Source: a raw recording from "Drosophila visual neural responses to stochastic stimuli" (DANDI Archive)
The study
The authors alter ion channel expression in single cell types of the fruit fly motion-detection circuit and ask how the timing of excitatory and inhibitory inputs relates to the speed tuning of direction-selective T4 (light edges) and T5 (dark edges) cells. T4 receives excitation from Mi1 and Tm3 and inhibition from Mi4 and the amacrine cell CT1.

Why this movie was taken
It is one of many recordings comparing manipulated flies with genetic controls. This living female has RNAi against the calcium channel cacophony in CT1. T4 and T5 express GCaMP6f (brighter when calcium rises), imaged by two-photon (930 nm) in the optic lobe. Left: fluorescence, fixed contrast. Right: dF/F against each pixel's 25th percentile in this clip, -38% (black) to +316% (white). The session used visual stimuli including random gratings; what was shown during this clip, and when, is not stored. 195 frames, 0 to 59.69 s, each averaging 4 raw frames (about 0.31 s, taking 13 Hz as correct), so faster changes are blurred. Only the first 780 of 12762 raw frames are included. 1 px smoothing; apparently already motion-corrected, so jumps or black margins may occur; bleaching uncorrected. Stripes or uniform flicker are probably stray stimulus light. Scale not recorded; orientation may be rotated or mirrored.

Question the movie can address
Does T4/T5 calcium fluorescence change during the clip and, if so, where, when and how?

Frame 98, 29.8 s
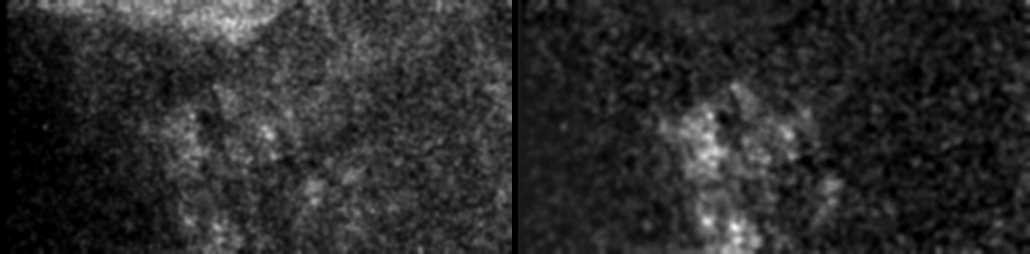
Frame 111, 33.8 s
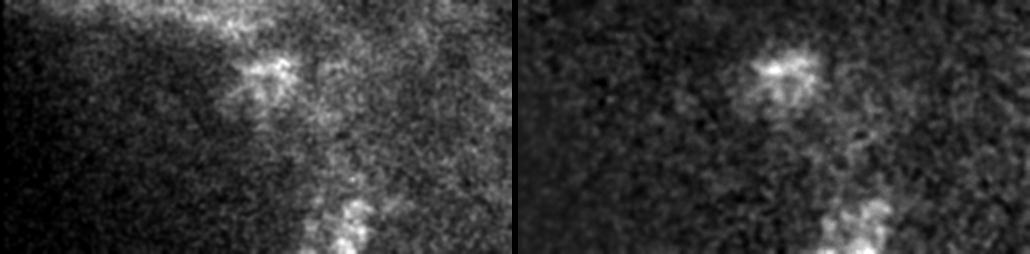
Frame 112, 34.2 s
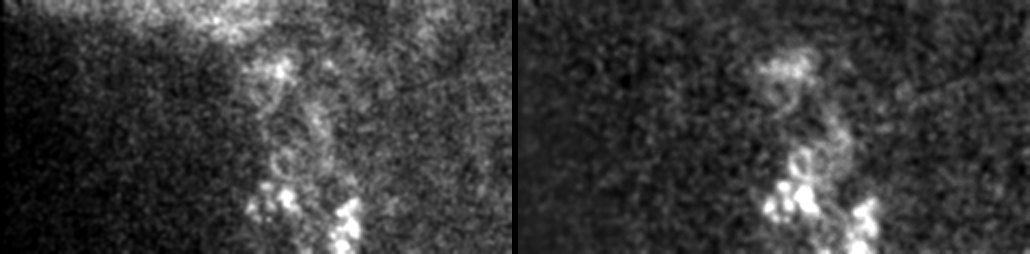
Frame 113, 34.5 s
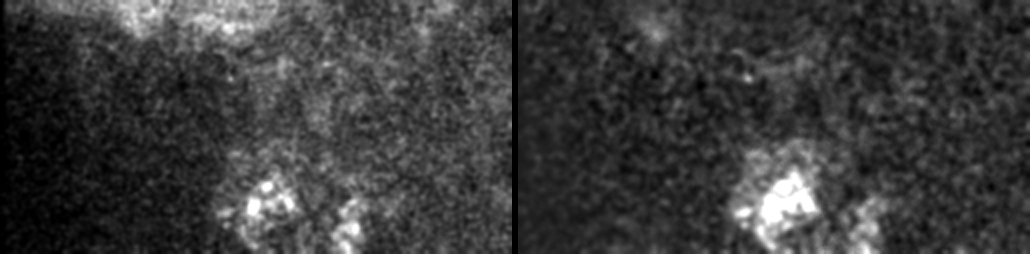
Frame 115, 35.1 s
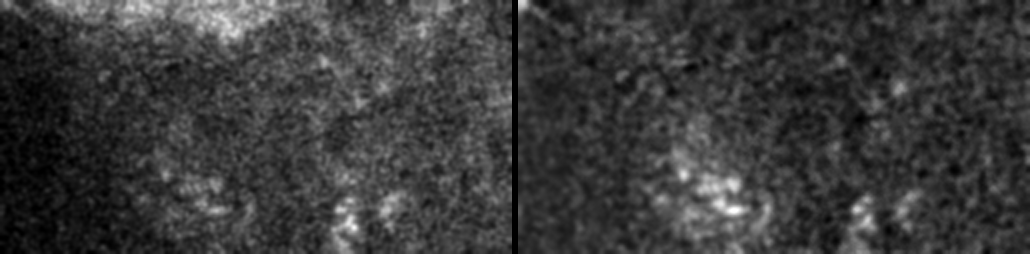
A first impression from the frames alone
Slow inward march of T4/T5 activity on a dim screen, absent from the other dim periods. Seen: from 28.3 s puncta light up at the sparse-zone border, become a mosaic by 29.8 s, then give way by 32.0-32.9 s to one branched patch further inward. The pace is several times slower than the edge sweeps, and stray light is at its floor. The two comparable dim periods, about 2-8.6 s and 53-56.6 s, are almost silent, so dim light alone does not explain it. Inference: it could be a low-contrast or slow stimulus shown only here, a rebound after the inward dark edge, or state-dependent activity such as fly movement. Weaker CT1 inhibition might permit a rebound, but one knockdown fly cannot show this. It follows the inward dark edge and has no counterpart after the outward one, which hints at a dependence on stimulus history.

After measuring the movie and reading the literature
Late motion-cell activity in darkness, probably stimulus-driven
In one dim stretch of the recording, patches of the fly's motion-detecting cells glow for about four seconds; two of five other flies, one of them a control without the knockdown, clearly do so in the same few seconds, so the activity need not come from the knockdown and probably follows the visual programme, although the stimulus record that would prove this is missing.

The test that would settle the cause, alignment to the stimulus or to later cycles, cannot be run: the record does not store the stimulus and only the first 60 s are available.

T4 and T5 cells signal moving light and dark edges. The question was whether a slow wave of their calcium activity at 28-33 s, on a dim screen, is special to a fly with weakened CT1.

The activity is real. Patches appear at frames 92-93, form a mosaic by frame 98 and shrink to one branched patch by frames 102-108. About 2.8% of block-frames exceed 5 noise units, against 0.04% and 0% in the other dim periods; block size, threshold and baseline do not change this. Averaging, dF/F scaling or motion correction did not produce it: the tests used the fluorescence panel, and shifts were at most 0.2 px. 'March' is too strong. The centre of activity moves outward from x=316 to 174, inward to 242, then back to 215-230: a stepwise hand-over, following the inward dark edge almost without a gap.

All 6 recordings follow one timetable of edge sweeps. In the same window, 2 of 5 other flies clearly show activity: knockdown fly 768 (5.7%) and unmanipulated CT1-driver control 2373 (3.7%). An RNAi-only control is weak (1.6%); 239 and 3293 lack a clear episode. The window is the most active of three dim ones in 5 of 6 flies, or 4 of 5 without the selected movie; this survives every setting tried, but it is post hoc and 239 passes narrowly. The knockdown is therefore not needed; whether it changes the size is untested.

I infer that the activity follows the visual programme (about 55%). Against this, its form differs between flies, and fine time courses do not correlate. Stray light does not rise uniformly, yet some row bands rise by 5-9 units, so neither a faint pattern nor true darkness is shown. The rivals are a delayed response 4-5 s after the inward dark edge (about 25%) and spontaneous or state-linked activity (about 17%). The outward dark edge has no counterpart, but direction and order are confounded, with one sweep each.

The source paper could not be opened. The nearest paper I opened, PMC8769539, images the same cells with moving edges and finds retinotopic, direction-tuned responses; the passages read describe no late activity. What remains is one timing coincidence of untested cause. I score it low: probably an ordinary stimulus-linked response, not specific to the knockdown.

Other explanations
1. Delayed response or rebound after the inward dark edge, without a new stimulus (about 25%). For: it follows that edge by about 4-5 s in the same columns; no uniform stray-light rise; no counterpart after the outward dark edge. Against: new patches start 4 s or more after the edge passed, too late for simple indicator decay. Direction and order are confounded, with one sweep of each per clip.
2. Fly-state or spontaneous activity (about 17%). For: form differs between flies, within-hold traces do not correlate, 239 and 3293 lack a clear episode. Against: hold is the most active dim window in 5 of 6 flies (4 of 5 without main). No behaviour trace exists.
3. Effect specific to weaker CT1 inhibition (about 2%). Against: the unmanipulated control 2373 shows 3.7%, main 2.8%, and knockdown fly 239 only 0.35%. Two controls and three knockdown flies cannot exclude a change in size.
4. Motion, focus or processing artefact (about 1%). The dF/F panel's 25th-percentile baseline could scale but not create this, since my tests used the fluorescence panel with other baselines. Averaging four frames blurs, and cannot make 4 s patches. Motion correction: shifts no more than 0.2 px in main. Excerpting can matter: it leaves one inward and one outward cycle, so it could make a chance event look phase-specific.

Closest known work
Nearest opened: PMC8769539 (passages), two-photon GCaMP6f imaging of T4/T5 axon terminals with ON and OFF edges in eight directions. Same: cells, indicator, kind of stimulus, retinotopic direction-tuned responses. Differs: the passages read describe no late activity on a dim screen. Left as new: only the timing of this episode, whose cause is untested.
PMC13211874 (passages): T4/T5 GCaMP6f with flashes and moving bars; control T4/T5 hardly respond to full-field flashes, and blocking C2/C3 makes T4 respond strongly. Same: inhibition restrains responses to non-motion stimuli. Differs: other cells manipulated; no such episode in the passages read.
PMC8371135 (passages): Tm9, Tm2 and CT1 carry ON information to T5; Tm9 has sustained responses to OFF flashes. A lead for lasting T5 activity in darkness, not a test.
PMC6917495 (not opened, abstract only): T5 shows fast depolarisation and persistent, offset hyperpolarisation, by whole-cell recording.

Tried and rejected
Stray light: the darkest-8% estimate suggested extra light at 28-33 s in main (27.4 and 26.6 against 22.5 and 22.8) and smaller rises in others. Bands of 57 rows and 30 rows show it is uneven, but it is not explained away: the rising bands are not simply those nearest the active patches. A global 10th-percentile test was dominated by slow intensity decline. The first block test took its baseline from the two comparison windows, which biases towards the hold, and black margins spoiled 3230; replaced by leave-one-window-out and own-window baselines. 3293 goes against the reading: its first dim window exceeds the hold at every setting, with a bright body that changes through the clip. 239 passes the ranking only narrowly (0.36 against 0.16%). Within-hold time courses show no shared fine structure. Searches on delayed, sustained or state-dependent activity gave no match.

